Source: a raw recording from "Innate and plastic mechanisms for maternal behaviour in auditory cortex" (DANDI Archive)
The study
Pup-naive virgin female mice can learn to retrieve isolated, calling pups while co-housed with a mother and litter. The authors imaged calcium in excitatory or inhibitory neurons of female auditory cortex while playing pure tones, recorded pup calls or tempo-morphed calls, to ask how much of the cortex's sensitivity to pup calls is innate and how experience and oxytocin shape it.

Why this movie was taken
It is one of many recordings in the collection, not chosen for what it shows, and may be uneventful. It shows the left auditory cortex in vivo of mouse EV23 (C57BL/6), a pup-experienced (co-housed) virgin female. Two-photon imaging of a calcium indicator (name not recorded) in excitatory neurons; a cell brightens as calcium rises with firing. Pure tones were played, but their times and frequencies are not given. One grey panel, 232 frames about 0.256 s apart (3.9 Hz), 0-59.14 s of clip time, from raw frames 1197-1430 of 1450. Running mean of 3 frames (0.8 s), so brief events are blurred in time; slight smoothing; fixed contrast, gamma 0.7. No motion or bleaching correction, so shifts of the image may not be activity. Scale and depth not recorded; the view may be rotated or mirrored.

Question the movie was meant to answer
Which excitatory neurons, if any, change brightness while tones are played, when, and are the changes isolated or shared between cells?

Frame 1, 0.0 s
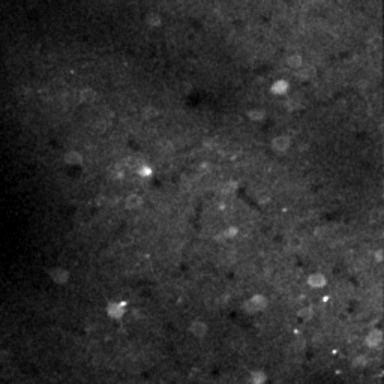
Excitatory neurons of the left auditory cortex are shown here in a living, pup-experienced virgin female. In mouse auditory cortex generally, thalamic and local inputs depolarise these cells. Spikes then open voltage-gated calcium channels, and the indicator brightens within a fraction of a second and fades more slowly as calcium is pumped out. Tone responses there are typically sparse, with neighbours often differing in preferred frequency, so the movie can show whether calcium rises stay in single cells or are shared, though without tone times it cannot tie them to sound.

At this moment most of the visible neurons look quiet. Several, such as the one below the brightest cell in the close-up, are dim rings, because the indicator fills the cytoplasm and stays largely out of the nucleus. The neuropil, a mesh of fine dendrites and axons, gives the haze between them, and the dark streak near the centre is probably a capillary, which carries no indicator.

The brightest cell in the close-up is filled across its soma. It may be firing, or it may simply hold more indicator, some of it in the nucleus; only a change over time can separate these. The small intense spots may be processes cut in cross-section or autofluorescent deposits.

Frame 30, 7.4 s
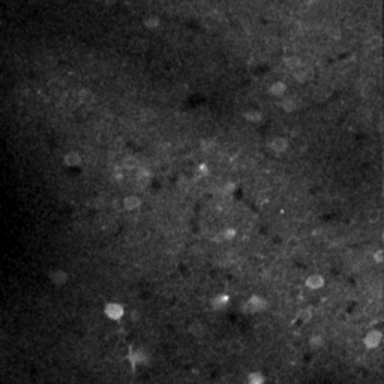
Excitatory neurons are firing in turn, each loading with calcium while most neighbours stay dim. The intense cell left of the central capillary peaks near 1.3 s and has lost most of its extra calcium by 3.6 s, so it was active rather than simply rich in indicator. A lower-right neuron then lights with its processes, peaking near 2.6 s, and a cell at the bottom edge follows within half a second. The ring-shaped cell below the first and the lower-left neuron peak near 3.8 s, and a neuron at the right edge of the lower-right cluster by 4.1 s. The lower-left neuron stays raised; a process below it and a branched structure are clear by 4.9 s. The lower-centre cell rises by 5.4 s.

Spikes probably admit calcium into soma and dendrites together, and sustained brightness suggests repeated firing or slow clearance. Five cells rise within about two seconds, but their staggered timing argues against one simultaneous volley. Tones or spontaneous activity could drive this.

Several intense spots have faded, so those were more likely active processes than autofluorescent deposits, although a slight focus shift could contribute.

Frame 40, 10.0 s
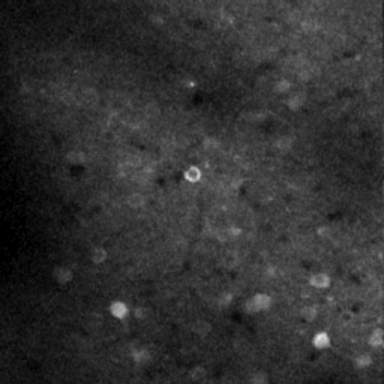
A lower-right excitatory neuron fires strongly in this interval. Its soma, only modestly above the neuropil at 7.4 s, brightens by 8.2 s and peaks near 8.7 s, along with an upward dendrite and a long, thin lateral process. Its neighbours hold position with no matching rise, so this looks like activity in one cell, probably a burst whose spikes spread into its processes and admit calcium there too. The processes then fade while the soma stays bright at 10.0 s. Thin processes usually clear calcium faster because of their high surface-to-volume ratio, but a small focus change could also hide them.

The lower-centre cell with the intense spot declines after 7.9 s, whereas the lower-left neuron remains loaded.

A central neuron appears abruptly as a bright ring at 10.0 s, with a fainter ring to its lower left. The tissue jumps sideways by about a quarter of a soma width between 9.2 and 10.0 s, and a fine spot disappears, so these cells may have moved into focus rather than fired. The neuropil brightens slightly across most of the field at the same moment. That could be diffuse activity in axons and dendrites, perhaps as the animal moved, or the movement itself altering the image.

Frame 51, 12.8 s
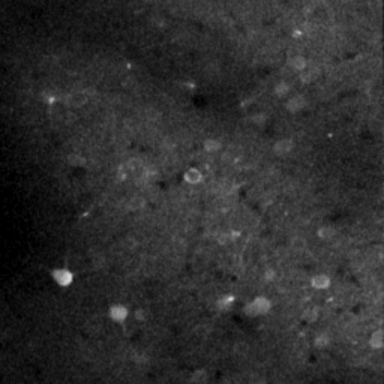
The far-left excitatory neuron now fires strongly. Its soma is dim through 11.3 s, brightens by 11.8 s and peaks near 12.3 s, when a long, thin process running toward the centre of the field is also lit. By 12.8 s that process has faded but the soma is still loaded. This repeats the earlier lower-right cell's sequence, which fits a burst spreading into neurites that clear calcium sooner than the cell body. That lower-right cell has meanwhile lost most of its extra calcium, about 4 s after its peak, but remains visibly above the neuropil.

The central ring peaks near 10.2-10.5 s, then dims gradually while its outline stays sharp and the tissue holds its new position. That makes a calcium transient more likely than the earlier note allowed, although the ring widens slightly, so focus may contribute. Two faint rings near the far-left cell brighten in turn, near 10.5 and 11.8 s.

The diffuse neuropil brightening peaks near 10.2 s, about 11% above its earlier level, and is gone by 12.8 s, although the tissue has not moved back. Sideways displacement alone therefore does not explain it; diffuse activity or a brief depth shift remains possible.

Strong firing still passes between scattered cells. The lower-left neuron stays bright throughout, and an upper-left spot with fine processes appears only at 12.8 s, probably a newly active dendrite.

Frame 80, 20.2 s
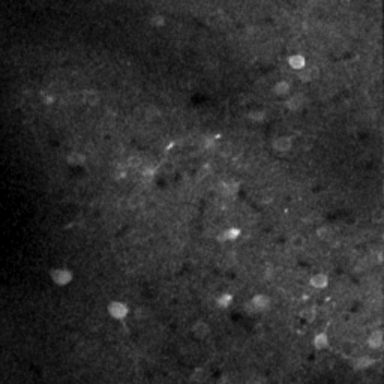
An upper-right excitatory neuron produces the strongest calcium rise here: barely above neuropil at 14.1 s, it is intense by 15.4 s and decays over the next 5 s. Its neighbours show no comparable rise, so this is probably a burst in one cell. As it fades, a dim nucleus reappears inside a brighter cytoplasmic rim, so its filled look at the peak may partly be display saturation.

The lower-centre cell rises again by 16.4 s, with a thin process above it. At 18.9 s, activity looks more shared: a cell near the centre flares with fine processes while the lower-left neuron and upper-left spot rebrighten. Common input, perhaps a tone, could do this, but so could chance overlap. By 20.2 s, the earlier lower-right neuron and its processes appear to light again, while an oblique central neurite brightens separately.

The far-left cell clears gradually, and the central ring fades from view by 16.4 s, which fits calcium removal, though defocus could contribute.

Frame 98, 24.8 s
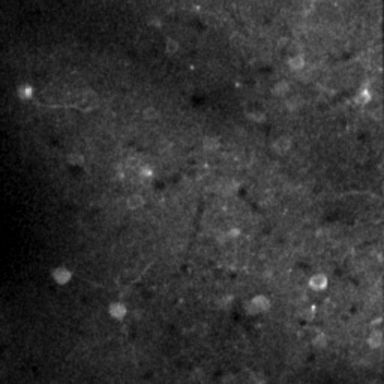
Excitatory neurons first fire locally, then several distant ones brighten almost together. A compact source left of the central capillary flares by 21.0 s and loses about half of that rise over the next 1.5 s. Near 22 s, two neurons in the lower-right cluster rise together: a ring, and a small soma touching the already active lower-right cell. Both peak at 22.3 s and fade over the next second, while the upper-right cell keeps clearing calcium.

Between 24.1 and 24.8 s, an upper-left soma and its long neurite, a cell near the right edge, and thin processes near the two lower-left neurons all appear; a lower-right ring also brightens. The neuropil begins to brighten at the same time over almost the whole field, most strongly around the right-edge cell. This is stronger evidence for shared activity than the 18.9 s overlap. Common thalamic or cortical input, perhaps tone-evoked, could recruit these elements.

Sideways movement is slight here, but faint new rings suggest a change of depth, which could reveal fine processes and alter the haze. The lower-left somata do not brighten with their nearby neurites, so those neurites are weaker evidence of firing. Most somata stay dim, so strong somatic recruitment is sparse even though the neuropil change is widespread.

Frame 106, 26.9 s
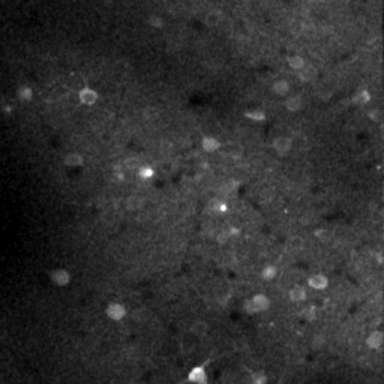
Excitatory neurons scattered around the centre now brighten almost together, the clearest shared activity so far. Between 25.1 and 25.9 s, a central multipolar neuron, the cell left of the capillary, a compact intense source, an elongated cell above and a lower-right neuron with a curved process all rise. An oblique neurite also lights, strongest near 25.9-26.1 s. Common input, perhaps tone-evoked, probably recruited this subset, though the running mean hides its exact order.

Recruitment then continues elsewhere: a neuron at the bottom edge, left of the one that fired near 2.6 s, appears by 26.1 s and is intense by 26.6 s, when the upper-left ring, previously faint, also lights with its fine processes. The lower-left pair stays nearly steady, so the strong somatic rises are selective. The neuropil, however, is brighter over almost the entire field, by about 15% at 25-26 s, and is falling back by 26.9 s. In mouse visual cortex, neuropil activity is coherent over at least 200 µm and more so than activity between cells (PMC5519560), so a broad input could lie behind both.

By 26.9 s, the central neuron's dendrites have largely faded while its soma stays lit, consistent with faster calcium clearance from thin processes. New dim rings suggest that a depth shift also contributes, especially to the weaker cells, the neurites and perhaps the haze.

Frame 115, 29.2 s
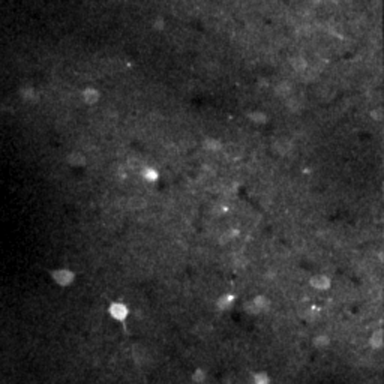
The shared activity gives way to staggered firing as one of the lower-left excitatory neurons bursts. Its soma is steady through 27.6 s, then intense by 28.2 s, when its downward dendrite and finer branches light too. Its paler neighbour does not rise with it, so this is probably a burst in one cell that admits calcium into soma and dendrites. By 29.2 s the distal branches have faded while the soma and proximal dendrite remain loaded, the same order of clearance as in earlier cells.

Other cells follow their own course. The bottom-edge neuron loses most of its calcium by 28.2 s as a neighbour to its right, already rising at 27.4 s, brightens. The upper-left ring dims slightly and then flares again with its fine processes, reaching its highest level near 28 s before fading, so it probably fired a second time. The lower-centre cell and its intense spot rise again from 28.4 s, and the source left of the capillary, dimming until 28.2 s, re-flares. Meanwhile the central multipolar cell fades.

At 29.2 s the other lower-left neuron brightens modestly with short processes, and lower-right spots appear. A sideways tissue shift near 29 s could contribute to these weaker changes.

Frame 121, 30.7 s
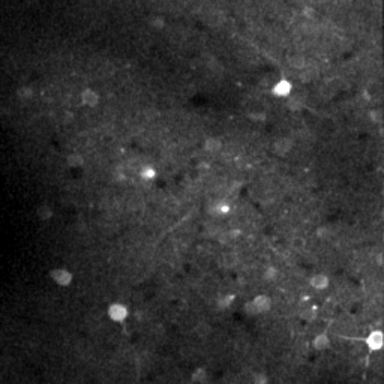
Two widely separated excitatory neurons now fire almost together. In the upper right, the active cell is the lower of the two there, not the one that burst near 15 s. It is a faint disk at 30.0 s, rises at 30.2 s and looks filled to saturation by 30.7 s, with a fine process running up and away. The lower-right edge neuron is barely raised at 30.2 s, then becomes an intense rim around a darker nucleus by 30.5 s, with its lateral and downward dendrites lit. Bursts probably admit calcium into soma and neurites in both.

Other elements join: the central compact source strengthens from 30.2 s, the source left of the capillary dims until 29.7 s and then recovers, the right-edge cell of 24.8 s rises weakly from 30.2 s, and the oblique neurite returns by 30.5 s. All four also brightened in the 24.6-26 s episode, which hints at a recurring input, perhaps tone-evoked, although the multipolar neuron does not rejoin. A lower-right neuron's upward dendrite appears at 30.7 s.

The neuropil again brightens over much of the field, but only by a few per cent. The bursting lower-left neuron and lower-centre spot decline meanwhile, so somatic recruitment stays selective. A slight tissue shift could contribute to the faint neurites, but hardly to the two strong somata.

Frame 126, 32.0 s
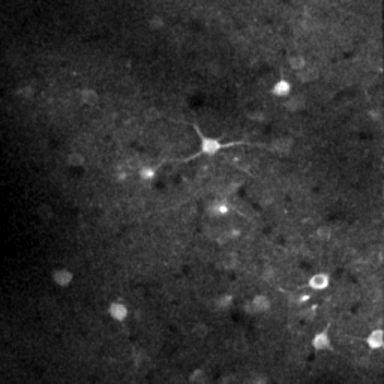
A central multipolar excitatory neuron bursts while the previous pair clears calcium. Its soma is a faint disk at 31.2 s, rises at 31.5 s and is strong by 32.0 s. Three dendrites light almost with it, probably basal branches lying in the imaging plane that admit calcium as spikes invade them. If this is the multipolar cell of 25.6 s, it has fired about a second after the compact source and oblique neurite returned, so any recurring input recruits cells with variable delay. One dendrite ends beside the cell left of the capillary, but that cell dims slightly, so nothing here shows one driving the other.

In the lower-right cluster, a ring-shaped neuron jumps at 31.7 s, its nucleus staying dark, and a lateral process follows; the cell below it brightens more gradually from 31.0 s. The edge neuron's dendrites nearly vanish while its soma stays loaded. Neighbours keep their outlines and brightness, so a focus shift is unlikely to explain the two abrupt rises.

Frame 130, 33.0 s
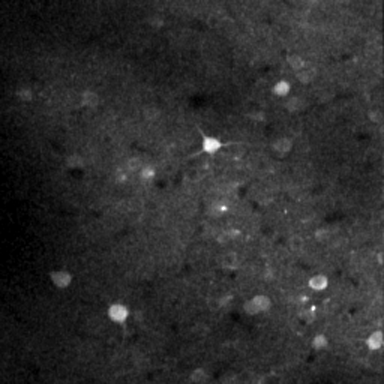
The run of firing is winding down, and most of the recently active excitatory neurons are clearing calcium. The central multipolar neuron holds its dendrites lit through 32.5 s, but by 33.0 s only short stubs remain beside a soma still near its peak. The upper-right cell dims and loses its fine process, the lower-right ring's lateral process is gone by 32.8 s, and the cell below it fades along with its upward dendrite. The edge neuron has already lost more than half of its extra calcium since 31 s, and the central compact source and the source left of the capillary decline. The neuropil falls with them, to its lowest level so far.

In the multipolar neuron the dendrites lose half of their rise within about half a second of peaking, while the soma has lost only about a tenth by 33.0 s. The tissue barely moves sideways over this time, so faster clearance from thin processes is the likelier reason. Some change of depth remains possible, because faint rings appear near the source left of the capillary and one of two small lower-right spots intensifies as the other fades.

The brighter lower-left neuron rises modestly and regains a downward process, perhaps with renewed firing. No new strong burst appears.

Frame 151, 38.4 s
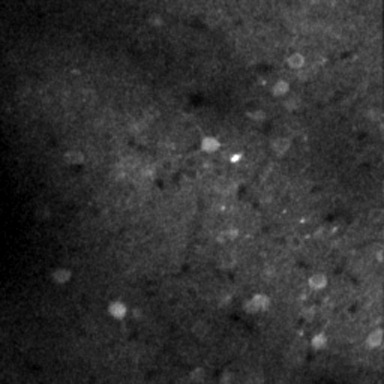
The excitatory network goes quieter as most loaded neurons clear calcium, until a few isolated sources fire again. The central multipolar cell loses its dendrites by 34.8 s and dims to a faint disk by 36.6 s. The upper-right, lower-left and lower-right edge cells also fade, and so does the central compact source.

Against this decline, a compact, elongated structure beside the multipolar neuron brightens at 34.8 s and stays intense from 35.8 to 38.4 s. It is much smaller than a soma, so it is probably a thick dendrite crossing the plane. Lasting seconds suggests repeated activity, since thin processes elsewhere cleared quickly. The tissue holds nearly still meanwhile, so focus alone is an unlikely cause.

A lower-right neuron bursts near 37.4 s, lighting its upward process, which is gone by 38.4 s. A group of small spots above the lower-right cluster, toward the right edge, flares with it, peaking near 37.6-37.9 s. The three brightest had flared together near 2.8 s, just as this neuron peaked, so they are probably branches of one neurite that may be driven along with it. The multipolar soma then recovers with a faint dendrite as an upper-right ring strengthens. These could share input, although refocusing may contribute.

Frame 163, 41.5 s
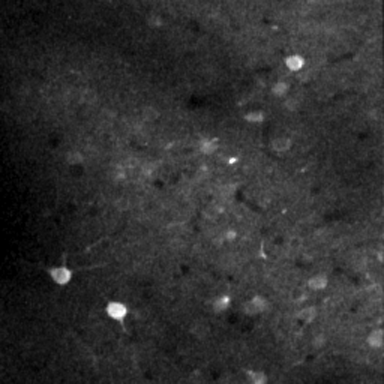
Excitatory neurons return to strong staggered bursts, and the two lower-left cells fire about two seconds apart. The upper-right ring, already rising, is intense by 38.9 s as the lower-right neuron re-lights its upward process. The brighter lower-left neuron is steady at 38.9 s, jumps by 39.4 s and stays loaded to 41.5 s with its downward dendrite still lit, which suggests repeated spikes rather than one brief burst. Its paler neighbour stays dim until a slight rise at 41.0 s, then flares by 41.5 s with several fine dendrites. Being neighbours evidently does not make them fire together; they probably receive partly different input.

The oblique neurite left of the multipolar cell, which lit near 20 s, lights again from 39.9 to 41.0 s. A small spot at the edge of the multipolar soma rises and falls with it both times, so the two are probably parts of one process passing in and out of the plane. The multipolar soma itself dims, so its recovery was brief.

The elongated cell beneath the upper-right group brightens near 40.5-41.0 s, and the lower-centre spot flares by 41.0 s. Focus may reveal some neurites, including a forked one near the lower-right cluster, but hardly explains the large somatic rises.

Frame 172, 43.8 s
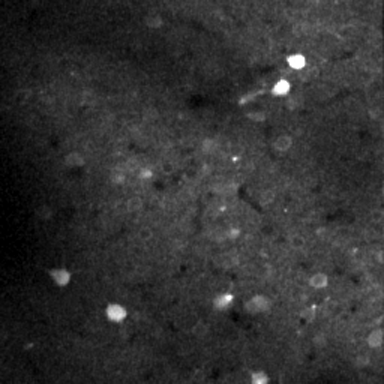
Two adjacent upper-right excitatory neurons fire in quick succession. The cell below the already active ring is a faint disk at 42.5 s and filled to saturation by 43.0 s, so a burst probably loaded it with calcium within half a second. The ring itself is dimming until 43.0 s, then re-brightens by 43.5 s and fills in by 43.8 s. Shared input with different delays, or one cell helping drive the other, could explain this, but so could chance.

A process running from the newly active soma strengthens by 43.5 s, consistent with spikes invading a dendrite. Part of it was faintly visible at 42.0 s, before the somatic rise, so focus or local dendritic activity may contribute.

Earlier, the source left of the capillary flares by 42.0 s and declines after 42.5 s, without the central compact source that had accompanied it before. The right-hand bottom-edge neuron brightens by 42.0 s with a side process that then fades. The lower-centre cell climbs to its strongest level yet by 43.0 s, just as the upper-right soma bursts. The lower-left pair clears calcium, losing dendrites first, although new faint rings suggest a focus shift helps hide them.

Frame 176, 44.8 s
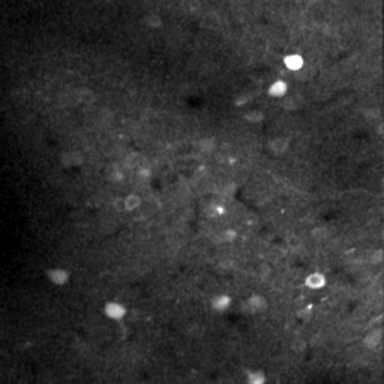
A ring-shaped excitatory neuron in the lower-right cluster fires as the upper-right pair begins to diverge. Its soma is only modestly above neuropil through 44.3 s, then its cytoplasmic rim jumps by 44.5 s and strengthens further by 44.8 s around a dark nucleus. This is probably a burst admitting calcium into cytoplasm, while the indicator is largely excluded from the nucleus. Nearby somata show no comparable rise, so the activity is again selective.

The compact central source brightens earlier, from 44.0 s, and stays intense, so the two overlap without starting together. The source left of the capillary, which rose with it near 25.6 s, is declining this time, so the two are evidently not one cell and do not always share input.

In the upper right, the lower cell and its process start to clear calcium, while its neighbour remains saturated, which suggests continued firing or a larger calcium load.

The tissue shifts after 44.3 s. The ring left of centre, the cell that fired near 3.8 s, a long thin process near the right edge and the lower-left neuron's downward process may therefore have come into focus, but the shift hardly explains the lower-right neuron's strong rise.

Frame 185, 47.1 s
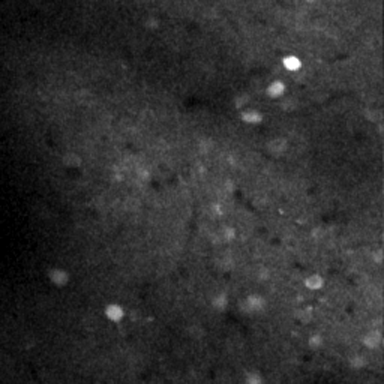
Calcium clearance dominates now, with only a few local rises against it. The lower-right ring neuron stays near its peak until 45.1 s, then dims steadily. By 47.1 s its nucleus contrasts much less with the rim, as expected if cytoplasmic calcium falls, though a small focus change would blur the ring too. The compact central source drops sharply by 45.6 s, and the lower-centre and right-hand bottom-edge neurons also fade. The uppermost upper-right cell stays saturated, so its own decline, if any, is hidden.

The lower-right neuron that burst near 37.4 s fires again, more weakly, by 46.1 s, as a branched neurite lights near the corner. The neurite is gone by 47.1 s while the soma persists. The same neurite lit with this neuron near 9 and 20 s, so it probably belongs to it.

The elongated neuron beneath the upper-right pair then rises from 46.6 s, probably by firing. However, its dim neighbour widens and fine structures blur at 47.1 s, when the tissue has jumped sideways, so refocusing may contribute.

The neuropil is several per cent brighter across most of the field near 45-46 s, then falls. The tissue is unsteady then, so diffuse activity and movement cannot be separated. The ring left of centre also fades, which fits either calcium removal or defocus.

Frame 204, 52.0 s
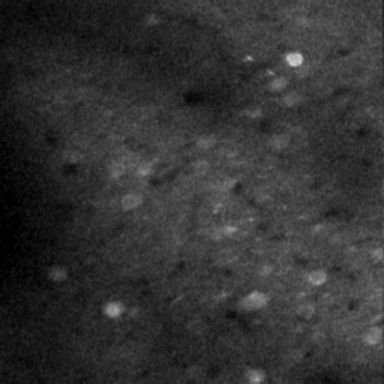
Calcium clearance continues across the excitatory network, interrupted by one weak, scattered renewal. The second upper-right cell and the elongated neuron beneath it both dim over several seconds, as pumps would lower calcium after spiking slows. The elongated cell's rise near 46.6 s was thus short-lived. The uppermost cell falls below saturation by about 48 s. Near 49 s it rebrightens, the ring left of centre returns more clearly, and the lower-right neuron rises slightly, all within about half a second. The image also sharpens then, so refocusing may add to the weaker two. The lower-right ring and the brighter lower-left neuron fade, while the right-hand bottom-edge neuron stays loaded.

The group of small spots toward the right edge that flared near 37.6-37.9 s flares again, bright by 49.2-49.7 s and mostly gone by 50.4 s. Its members rise and fall together as before, so they are probably branches of one neurite, and their brevity fits fast clearance in thin processes.

Two spots appear beside the upper-right cells at 52.0 s, when the neuropil is also brightening across the field. Fine structures are smeared then, so tissue movement may explain those spots and contribute to the haze.

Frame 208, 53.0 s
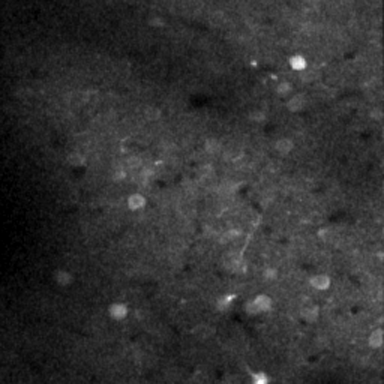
Excitatory neurons are firing again after the quiet stretch, with distant somata rising almost together on top of a broad brightening. The right-hand bottom-edge neuron, still moderately loaded at 52.0 s, jumps by 52.2 s and stays intense to 53.0 s with an upward process lit, so a renewed burst probably admits calcium into both soma and dendrite. The uppermost upper-right cell rises alongside and looks filled by 52.5 s, while the lower-left neuron and large lower-centre soma change little. Shared input, perhaps tone-evoked, or chance overlap could explain the pair.

The neuropil brightens across virtually the whole field, peaking near 52.5 s at almost 20% above its level before 51.5 s, the largest swell so far, and falls again by 53.0 s. The tissue jumps at the same time. The animal probably moved, which could have brought a diffuse change in cortical activity, shifted the imaging depth, or both; the largely steady lower-left soma argues against a uniform brightening of every structure.

Activity then appears elsewhere: the lower-centre spot strengthens from 52.5 s and is intense by 53.0 s, and a thin neurite below the central capillary emerges at 52.7 s and lengthens in view. The ring left of centre is crisper and brighter. Refocusing may reveal that neurite and part of the ring. The two spots beside the upper-right cells persist in the sharper image, which makes brief motion smear an unlikely cause.

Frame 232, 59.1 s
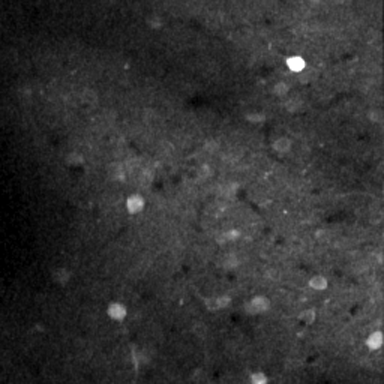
Excitatory neurons keep firing in staggered bursts to the end of the clip. The lower-right edge neuron, dim at 54.0 s, is intense by 55.0 s with its lateral and downward dendrites lit. Its nucleus, dark at first, is lost in saturation by 56.1 s, and its dendrites clear before its soma. This repeats its 30.7 s burst, but the second upper-right cell, which fired with it then, stays at baseline. One input therefore does not regularly drive both. The uppermost upper-right cell is declining at 55 s and bursts only between 58.1 and 59.1 s.

Near 54.0-55.0 s, a neuron below the upper-right group briefly lights with its side processes. The brighter lower-left neuron rises by 57.1 s, its downward process and the branched structure beyond it by 57.9 s. The same order, with a similar lag of about a second, was seen near 4-5 s. That lag is far too long for one spike travelling down a dendrite, so the distal part may belong to another cell or reflect later firing.

The ring left of centre peaks near 53.8 and 56.6 s and rises again after 58.1 s, which repeated firing explains better than focus. Overall, strong somatic activity is sparse and mostly staggered, with occasional overlaps and brief field-wide neuropil swells that cannot be tied to tones.

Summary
Excitatory neurons of auditory cortex integrate thalamic and local input; their spikes open calcium channels, and the indicator brightens in soma and dendrites until calcium is cleared. Here, a minority of cells fired strongly while most stayed dim.

Strong somatic activity was mostly staggered: five cells in turn by 4.1 s, a lower-right cell near 8.7 s, the far-left cell near 12.3 s and the uppermost upper-right cell near 15.4 s. Recruitment was broadest at 24.1-26.6 s, when scattered cells and neurites brightened almost together. A lower-left burst followed at 28.2 s, the second upper-right cell and the lower-right edge cell rose together at 30.2-30.7 s, and the central multipolar neuron lit with its dendrites at 32.0 s.

After a quieter period, the lower-left neighbours rose separately, by 39.4 and 41.5 s, and the upper-right pair by 43.0-43.8 s. Clearance dominated from about 45 to 52 s before bursts resumed.

Beneath these bursts, the neuropil brightened briefly across most of the field near 10, 25, 31, 45-46, 52 and 56 s, by about 6-19%. The swells near 10 and 52 s came with clear tissue jumps; the one near 25 s did not.

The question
The movie answers this partly. It clearly identifies active somata, including the multipolar neuron (faint at 24.8 s, strong with dendrites at 32.0 s), the upper-right pair (both intense at 44.8 s), the lower-right ring (31.7 and 44.5 s) and the edge neuron (30.5 and 55.0 s).

Most large rises were isolated in time. At 25.3-26 s, six of 25 followed sources rose within 0.8 s, more than shuffled timing usually gives (about 1 shuffle in 25 matched it), but this no longer holds if weak rises are counted. The smaller overlaps, such as 30.2-30.7 s, are within what chance produces. Changes were also shared in a second sense: the neuropil swells were nearly field-wide, though weak beside somatic bursts, and movement or depth shifts may contribute to them. No clear rhythm in the neuropil or in the onset times marks a tone schedule. Without tone times, no event can be called tone-evoked; smoothing, saturation and focus changes also limit timing, amplitude and the weaker events.

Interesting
1. Dendrites dimmed before somata. Multipolar dendrites lost half of their rise in about 0.5 s, the soma in about 2 s; in the edge neuron at 31 s it was 0.5 against 1.3 s. The tissue barely moved sideways at 32-33 s, so faster clearance from thin processes is likely; moderate confidence. Fast volumetric imaging with a static structural marker would exclude depth shifts.

2. The lower-right ring and the ring left of centre both have their darkest nuclei as the rim brightens (near 31.7, 44.5 and 53.8 s), and the contrast fades as the rim dims. Calcium crosses the nuclear envelope freely in cultured hippocampal neurons (PMC1950097), so exclusion of indicator from the nucleus, plus light from above and below the plane, is a likelier reason than a calcium barrier. The filled look of the ring left of centre at 59.1 s may partly be a change of depth; low confidence. A nuclear marker and z-stacks would test it.

3. The field-wide neuropil swells may be diffuse synaptic and axonal activity, perhaps linked to movement. Neuropil is coherent over at least 200 µm in visual cortex (PMC5519560), but axial shifts during locomotion also change brightness (PMC7318612). Low confidence. Running speed, a static second-colour marker and tone logs would separate these.

4. The central compact source and the source left of the capillary rose together near 25.6 and 30.5 s, with an oblique neurite, but separately at 21, 42 and 44 s. They are therefore different cells or processes that sometimes share input; moderate confidence. Tracing and motion-corrected correlations over the full recording would test this.

